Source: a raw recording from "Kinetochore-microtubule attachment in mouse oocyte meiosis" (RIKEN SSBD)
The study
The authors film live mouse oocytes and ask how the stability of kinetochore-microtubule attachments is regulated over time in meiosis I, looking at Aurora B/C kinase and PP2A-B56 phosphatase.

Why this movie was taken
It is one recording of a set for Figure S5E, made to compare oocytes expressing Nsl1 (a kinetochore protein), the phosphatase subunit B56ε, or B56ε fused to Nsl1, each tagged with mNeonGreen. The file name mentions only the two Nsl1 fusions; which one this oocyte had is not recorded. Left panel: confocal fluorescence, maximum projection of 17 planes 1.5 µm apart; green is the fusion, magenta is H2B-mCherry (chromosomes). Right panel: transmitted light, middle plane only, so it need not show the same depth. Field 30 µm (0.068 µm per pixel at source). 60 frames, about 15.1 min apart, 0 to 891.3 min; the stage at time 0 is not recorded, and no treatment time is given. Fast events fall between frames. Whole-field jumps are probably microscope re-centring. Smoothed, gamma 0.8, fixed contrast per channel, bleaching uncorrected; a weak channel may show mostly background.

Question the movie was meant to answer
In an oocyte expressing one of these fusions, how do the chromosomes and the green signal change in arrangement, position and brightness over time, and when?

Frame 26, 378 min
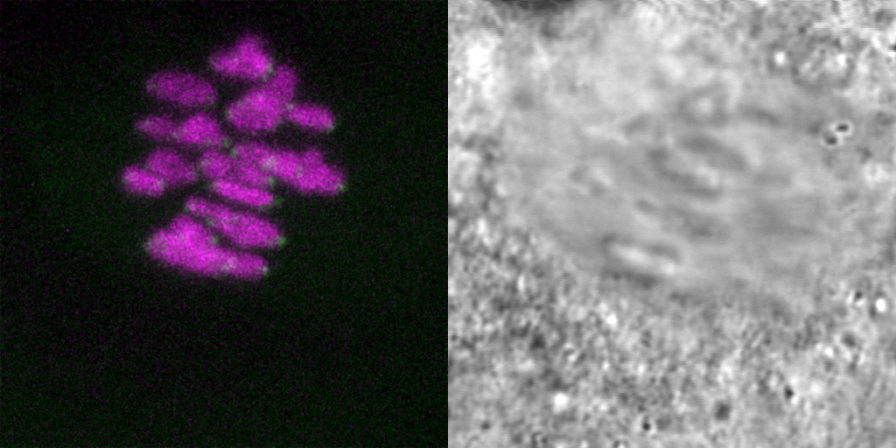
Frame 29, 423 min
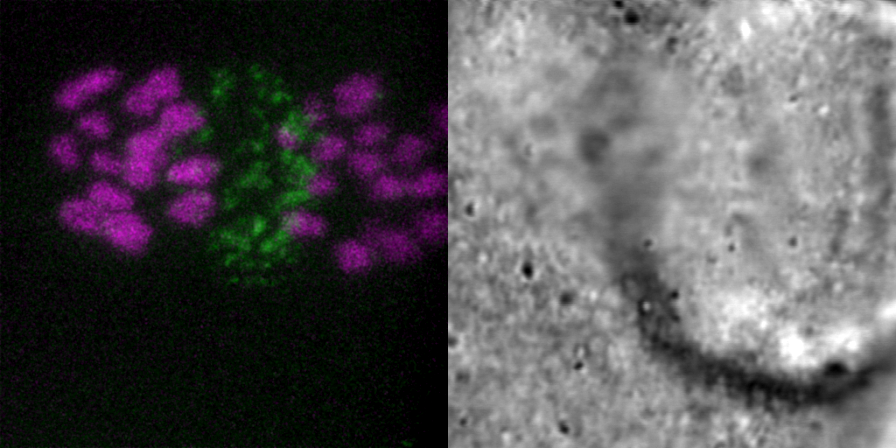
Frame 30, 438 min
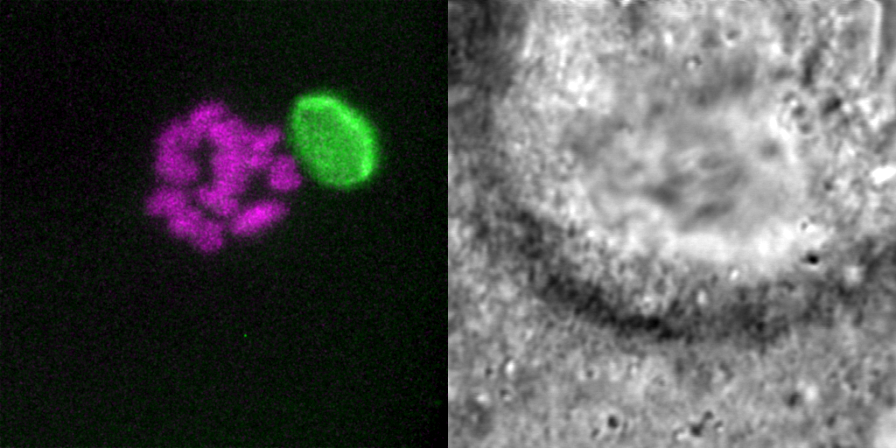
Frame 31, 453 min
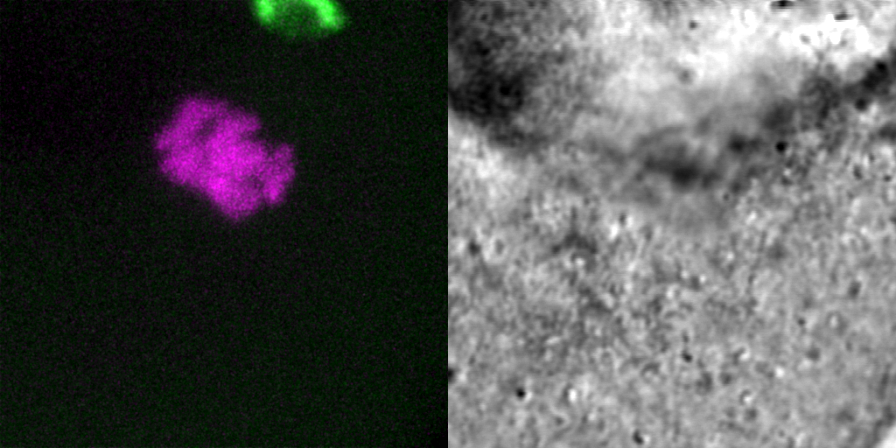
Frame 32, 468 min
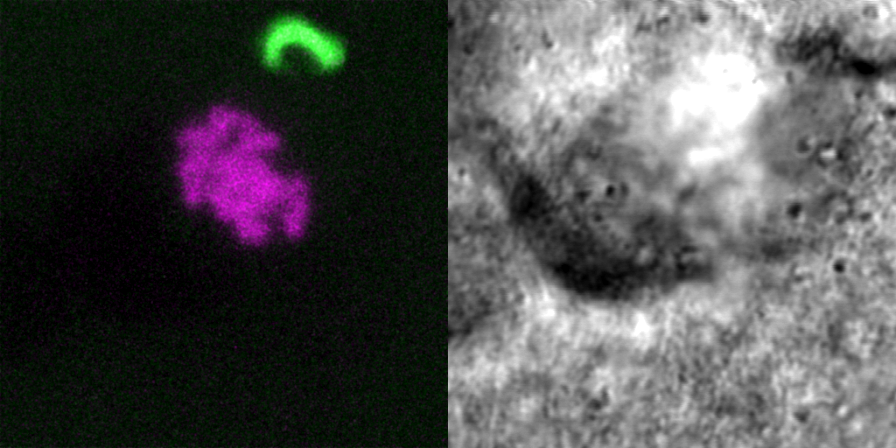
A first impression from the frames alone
At anaphase the fusion fades from kinetochores and fills the midzone, which may point to the B56ε part of a fusion. Seen: foci mark bivalent ends at 393 min. At 423 min they are few and weak while a granular mNeonGreen band fills the gap between the chromosome sets. At 438 min a far brighter, sharply bounded oval with a bright rim has replaced the band. Established: in human cells Mis12-complex proteins generally remain at kinetochores through anaphase, whereas PP2A-B56 is recruited to the anaphase central spindle through KIF4A. Inference: the B56ε part could carry the fusion to the midzone, so the band might serve as a readout of construct identity. The notes report a band in some oocytes of the set and not in others, which would fit. If so, the tether is not kinetochore-exclusive after anaphase onset and may place phosphatase where Aurora B works in cytokinesis. Overexpressed Nsl1, trapping in the dense midbody, or local translation could also explain it.

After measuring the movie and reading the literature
Kinetochore fusion protein fills the anaphase midzone
In three of the four mouse oocytes examined, a green fusion protein seen at chromosome attachment sites also builds up between the two chromosome sets as they part, but which part of the fusion takes it there is untested because the construct in each cell is not recorded.

In three of four oocytes the fusion collects between the chromosome sets as they part. What takes it there is untested: the decisive test, knowing each oocyte's construct, cannot be run on this deposit.

In the main oocyte, foci at bivalent ends hold at 31 units through 393 min, slip to 21 at 408 min before visible separation, and reach noise (8) at 438 min. At 423 min green puncta fill the gap: mid-gap contrast goes from 2.4 to 26.7 while the sets move from 6.7 to 15.7 µm apart. A saturated oval of about 37 µm2 replaces them, later folds, and leaves the field. Calling it a midbody is inference.

L14 shows a similar punctate array, in one frame, then a compact body. L6, at 5-min spacing, shows a plain gap at f66, puncta at f67, a plate by f69, compaction by f73. L4 has no band at f83-85, with sets 11-21 µm apart: contrast 5.4-6.8, against 37-50 in L6 at 16-21 µm. Adding the main oocyte's band to L4, scaled to L4's foci, is readily detected even at half strength; L6's weaker band is detected clearly in f85, marginally in f84. So L4 lacks a band of comparable strength, not necessarily all midzone protein.

Fading foci and the band are separable. Foci fall in all four oocytes, including bandless L4 (34 to 8). L6 keeps foci (77 to 50) while its band forms, though they drop to 22 afterwards. The main oocyte's oval exceeds all green on chromosomes beforehand, suggesting a cytoplasmic or new supply; saturation and projection make that approximate. Projection could shift green into the gap in one frame but not build L6's ordered sequence.

B56ε as carrier is plausible, about 45%. PP2A-B56 works with KIF4A at the human central spindle, and worm oocyte B56 goes to the central spindle in anaphase I. Against it, L6 has dots from the germinal vesicle on, as plain Nsl1 might, while L4 gains foci late and loses them, as B56 might. MI length does not separate the groups (5.0, 5.3, 6.0-6.5 h with band; 6.2 h without). Prc1, at kinetochores then midzone in mouse MI, offers an Nsl1-side route. Trapping also remains.

The nearest opened paper is the worm study (PMC7787666). New, at most, is a mouse case with an unidentified Nsl1/B56ε-set fusion. The source abstract does not mention it; the full paper could not be read.

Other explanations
1. Nsl1, or kinetochore complex built on overexpressed Nsl1, goes to the midzone, for example with Prc1, which is at mouse MI kinetochores through Ndc80 and at the midzone in anaphase I. About 25-30%. For: fits puncta, and fits L6 being plain Nsl1. Against: no paper found showing Nsl1 there.
2. Trapping in the dense midbody, or local translation: about 15-20% as main cause. For: the late body is very bright and exceeds chromosome green at f27. Against: in 1 of 1 suitable 5-min movie (L6) puncta appear within 5 min of a plain gap; L4 shows no band despite high early cytoplasmic green (80-90 at the start, falling to display black before anaphase, so this argument is weak).
3. L4 is a false negative through low signal or field of view: about 10%. Spike-in test: L10's band scaled to L4 foci raises contrast from 7.5 to 27 (f84) and 4.3 to 27 (f85), clearly detectable, and still at half strength (15, 14). L6's band gives 14-16 over 10 (f84, weak) and 11-14 over 5 (f85); at a quarter strength it would be missed. No body is seen in L4 from f85 to f117 (off-chromosome maximum 3-10, against 37-153 in L6 f67-85), but a later body could lie outside the field.
4. Artefact of projection, bleed-through or contrast as the whole cause: below 2%.

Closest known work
Nearest opened: PMC7787666, C. elegans oocyte meiosis I: B56α/PPTR-1 only on the central spindle in anaphase I, B56γ/PPTR-2 on central spindle and chromosomes, dependent on the BUB-1 LxxIxE motif. Same: B56 and the oocyte central spindle in anaphase I. Differs: worm, known constructs, no Nsl1 fusion. What is left as new: that an unidentified Nsl1/B56ε-set fusion does this in mouse oocytes, in 3 of 4.
PMC7108865, PMC7041678 (opened): cite Bastos 2014 (PMC4274259, not openable) for PP2A-B56 with KIF4A at the human anaphase central spindle; mitosis.
PMC12357305 (opened): review proposing that B56 redirects from BubR1 to KIF4A in anaphase; no oocyte data there.
PMC7253481 (opened): mouse oocyte Prc1, kinetochores then midzone; different protein.
PMC5268449 (opened): Kif4 in mouse oocytes; no B56 in the passages read.
PMC7072534 (opened): review of PP2A-B56 in mouse MI; no midzone, midbody or central spindle passage returned.
PMC13336412 (opened): MIS12 in mouse oocytes; no midzone or midbody passage returned.
PMC10979585 (abstract only): KIFC3, centromeres to telophase midbody in mouse oocytes.

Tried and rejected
Simple transfer from kinetochore to midzone as a general rule: not supported (band with foci in L6, foci loss without band in L4). Guessing construct from foci, brightness, MI length or the band: rejected, as they disagree and brightness scaling is per movie. My earlier use of L6's short MI as support for B56ε-Nsl1 is withdrawn, because L10 has the band with an MI as long as L4's. The foci measure was contaminated by the oval (44.9 at f30); excluding the object gives 8. Gap contrast in a check is invalid for L14 f23 (3.5; two sets not both in field) and for metaphase frames where foci fall inside the box (L6 f65, 67.1; L14 f22, 11.6).

